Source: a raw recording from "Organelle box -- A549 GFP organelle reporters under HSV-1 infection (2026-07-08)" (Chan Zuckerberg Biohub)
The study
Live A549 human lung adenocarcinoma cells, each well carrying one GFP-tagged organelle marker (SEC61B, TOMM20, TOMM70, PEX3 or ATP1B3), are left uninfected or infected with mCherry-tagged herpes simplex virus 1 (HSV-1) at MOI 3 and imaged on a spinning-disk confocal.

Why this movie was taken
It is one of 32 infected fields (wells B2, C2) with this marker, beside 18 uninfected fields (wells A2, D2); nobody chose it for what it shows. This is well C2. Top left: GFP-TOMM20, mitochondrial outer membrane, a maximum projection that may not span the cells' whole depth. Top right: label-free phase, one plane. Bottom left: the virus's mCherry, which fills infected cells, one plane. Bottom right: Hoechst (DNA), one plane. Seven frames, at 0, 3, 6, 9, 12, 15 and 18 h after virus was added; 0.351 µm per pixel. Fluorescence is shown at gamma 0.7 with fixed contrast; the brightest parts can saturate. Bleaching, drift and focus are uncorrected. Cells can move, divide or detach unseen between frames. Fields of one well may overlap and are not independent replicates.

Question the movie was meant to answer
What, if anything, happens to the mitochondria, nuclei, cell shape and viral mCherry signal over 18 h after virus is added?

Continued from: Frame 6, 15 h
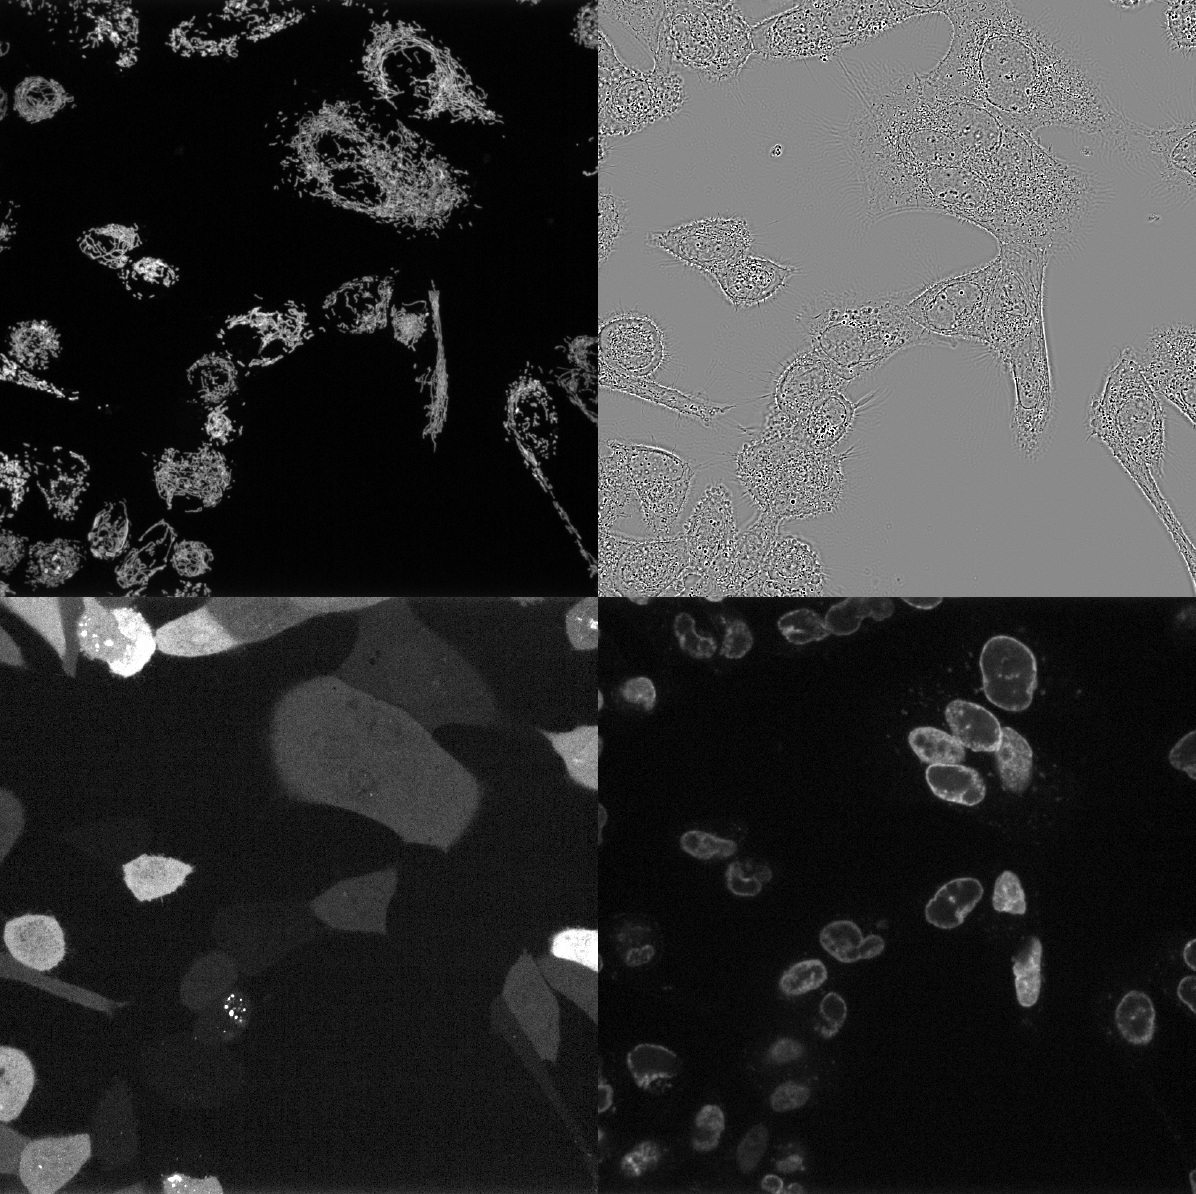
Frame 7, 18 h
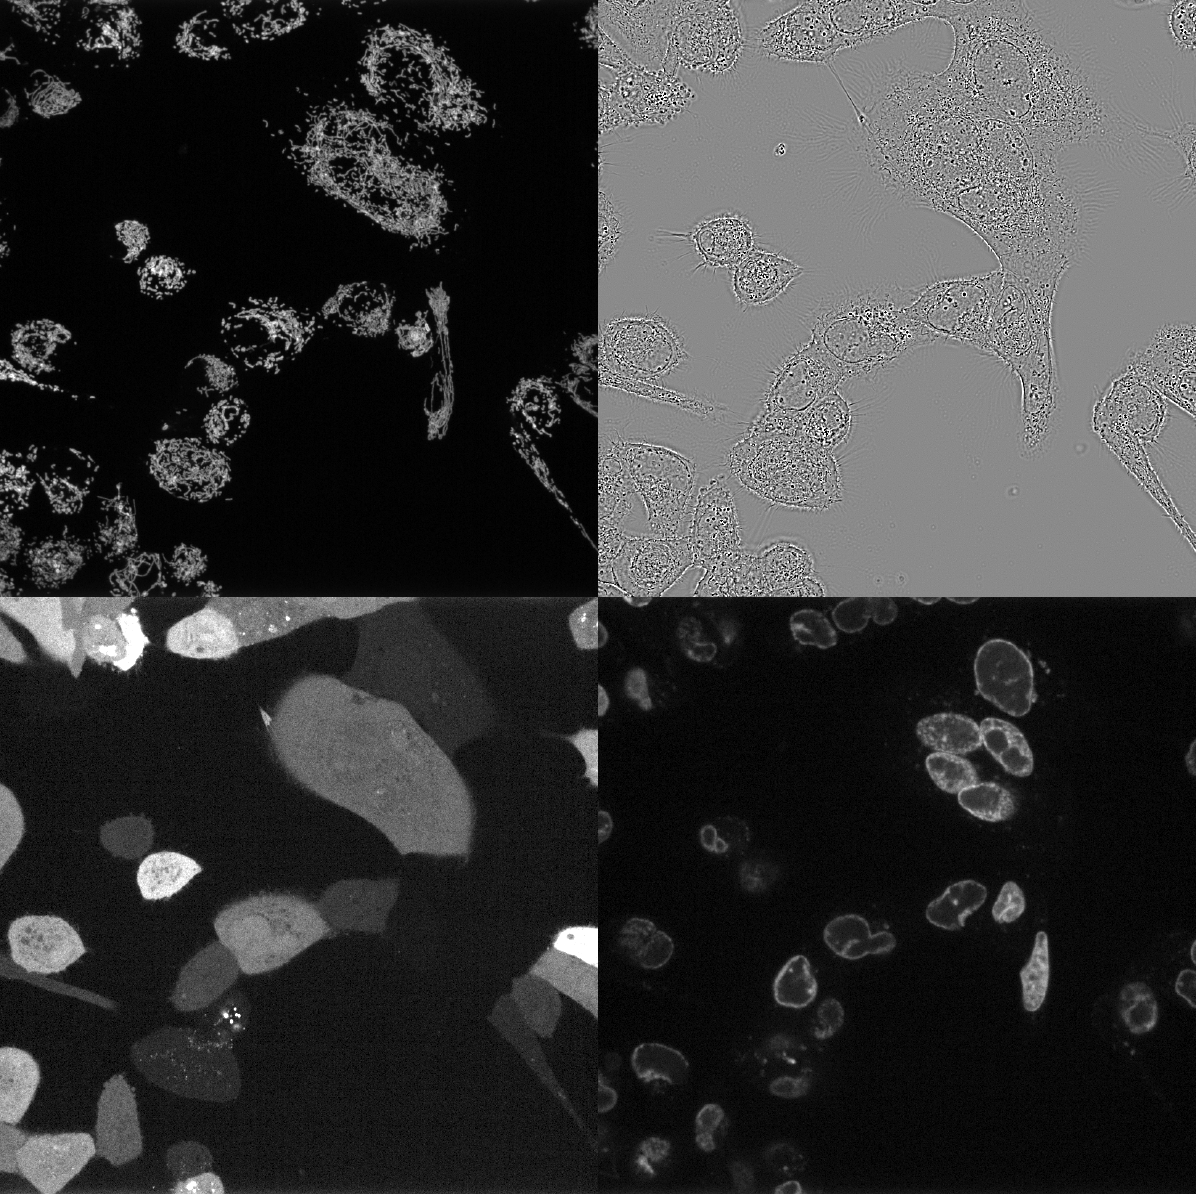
Infection now reaches most cells, with late starters catching up fast. In the central chain, the vesicle-laden cell climbs roughly twentyfold in mCherry and passes its round-nucleus neighbour, which began earlier but has nearly levelled off; the large upper cell has also plateaued. Expression rate therefore varies as well as onset, perhaps through viral dose or host state. The adjoining oval nucleus changes from textured to a cleared interior with a chromatin rim as its reporter rises.

The partner in the left-central pair, faint at 15 h, now expresses clearly, with chromatin drawn into small rings, and has rounded again onto retraction fibres, so its re-spreading was temporary. The left-margin positive cell has partly re-spread from its rounded state, drawing out one pointed edge: cell shape is not a one-way readout.

TOMM20-marked tubules shorten in a lower-left cell whose mCherry rises steeply and now in the large upper cell, whose mCherry is steady, supporting a late fission bias or reduced fusion. The elongated dark cell keeps long tubules and textured chromatin. The lower-left cell with the emptied nucleus still shows no clear mCherry. The four-nucleus compartment nearly doubles evenly, supporting shared cytoplasm without showing how it arose. No mass detachment or lysis is evident.

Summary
HSV-1 delivers its genome to the nucleus, where viral transcription and DNA replication can reorganise chromatin; mCherry reports viral expression cell by cell. From 0 to 3 h, A549 cells stayed reporter-dark, with textured chromatin and mostly tubular TOMM20-marked mitochondria. By 6 h, cells had contracted, gaps had opened, mitochondria formed perinuclear cages, and one faint patch of mCherry appeared. At 9 h a subset clearly expressed mCherry, and several of these nuclei had cleared interiors with chromatin at the rim, consistent with viral replication compartments; one nucleus emptied in a cell that stayed reporter-dark to 18 h. Expression spread from 12 to 18 h until most cells were positive, at very different levels. Mitochondria in many expressing cells became shorter rods or fragments between 12 and 18 h, probably through a shift toward fission or reduced fusion. A few cells rounded or re-spread reversibly. An elongated dark cell kept long tubules and textured chromatin, and no mass lysis was evident.

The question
The movie and its controls answer much of this. mCherry rises clearly and asynchronously, from near background at 6 h to most cells at 18 h; three uninfected fields stay dark. Nuclei shift from textured to cleared interiors with chromatin rims from 9 h onward, sometimes before or without obvious reporter, while uninfected nuclei stay textured. Cell-covered area falls from about 75% to 53% of the field, as it does in two other infected fields (one from the same well), whereas uninfected cells divide and spread until they cover nearly everything. Contraction thus goes with the infected condition and precedes clear mCherry. Mitochondria lengthen and redistribute by 6–9 h and often shorten by 15–18 h in infected fields, while uninfected cells mostly keep dense crescents. Other work reports both elongated networks in infected fibroblasts (PMC7948757) and fragmentation in human monocytic cells (PMC8609356). Tubules persist in some cells, and swollen mitochondria existed at 0 h. Three-hour gaps, single-plane nuclei and few wells leave order and frequency uncertain; nothing here separates viral gene expression from other effects of the inoculum.

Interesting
1. Cells may fuse. At 9 h, four nuclei in the upper cluster were associated with three mitochondrial networks, one probably binucleate; at 12 h one very faint even mCherry glow spanned all four, and by 15 h it was bright with intermingled mitochondria. Two lower-chain cells also seem to merge between 12 and 15 h. I am moderately confident in a shared cytoplasm, less in fusion. Frequent imaging with a membrane marker, mixed differently labelled cells and glycoprotein-B-null virus would test it.

2. Nuclear remodelling and reporter can separate. A lower-left cell has an emptied, rimmed nucleus from 9 to 18 h without clear mCherry, and within the shared compartment cleared and textured nuclei sit side by side at 12 and 15 h. Reporter loss or silencing, and separate viral genomes in each nucleus, are possible causes. The mismatch is clear, its cause unknown; label ICP8 and viral DNA and track the nuclei.

3. Reporter onset does not predict expression rate: the vesicle-laden cell overtook its earlier-starting neighbour between 15 and 18 h. Genome dose or host state could explain this. The reversal is clear, its cause unknown; count incoming genomes and follow single cells with immediate-early and late reporters.

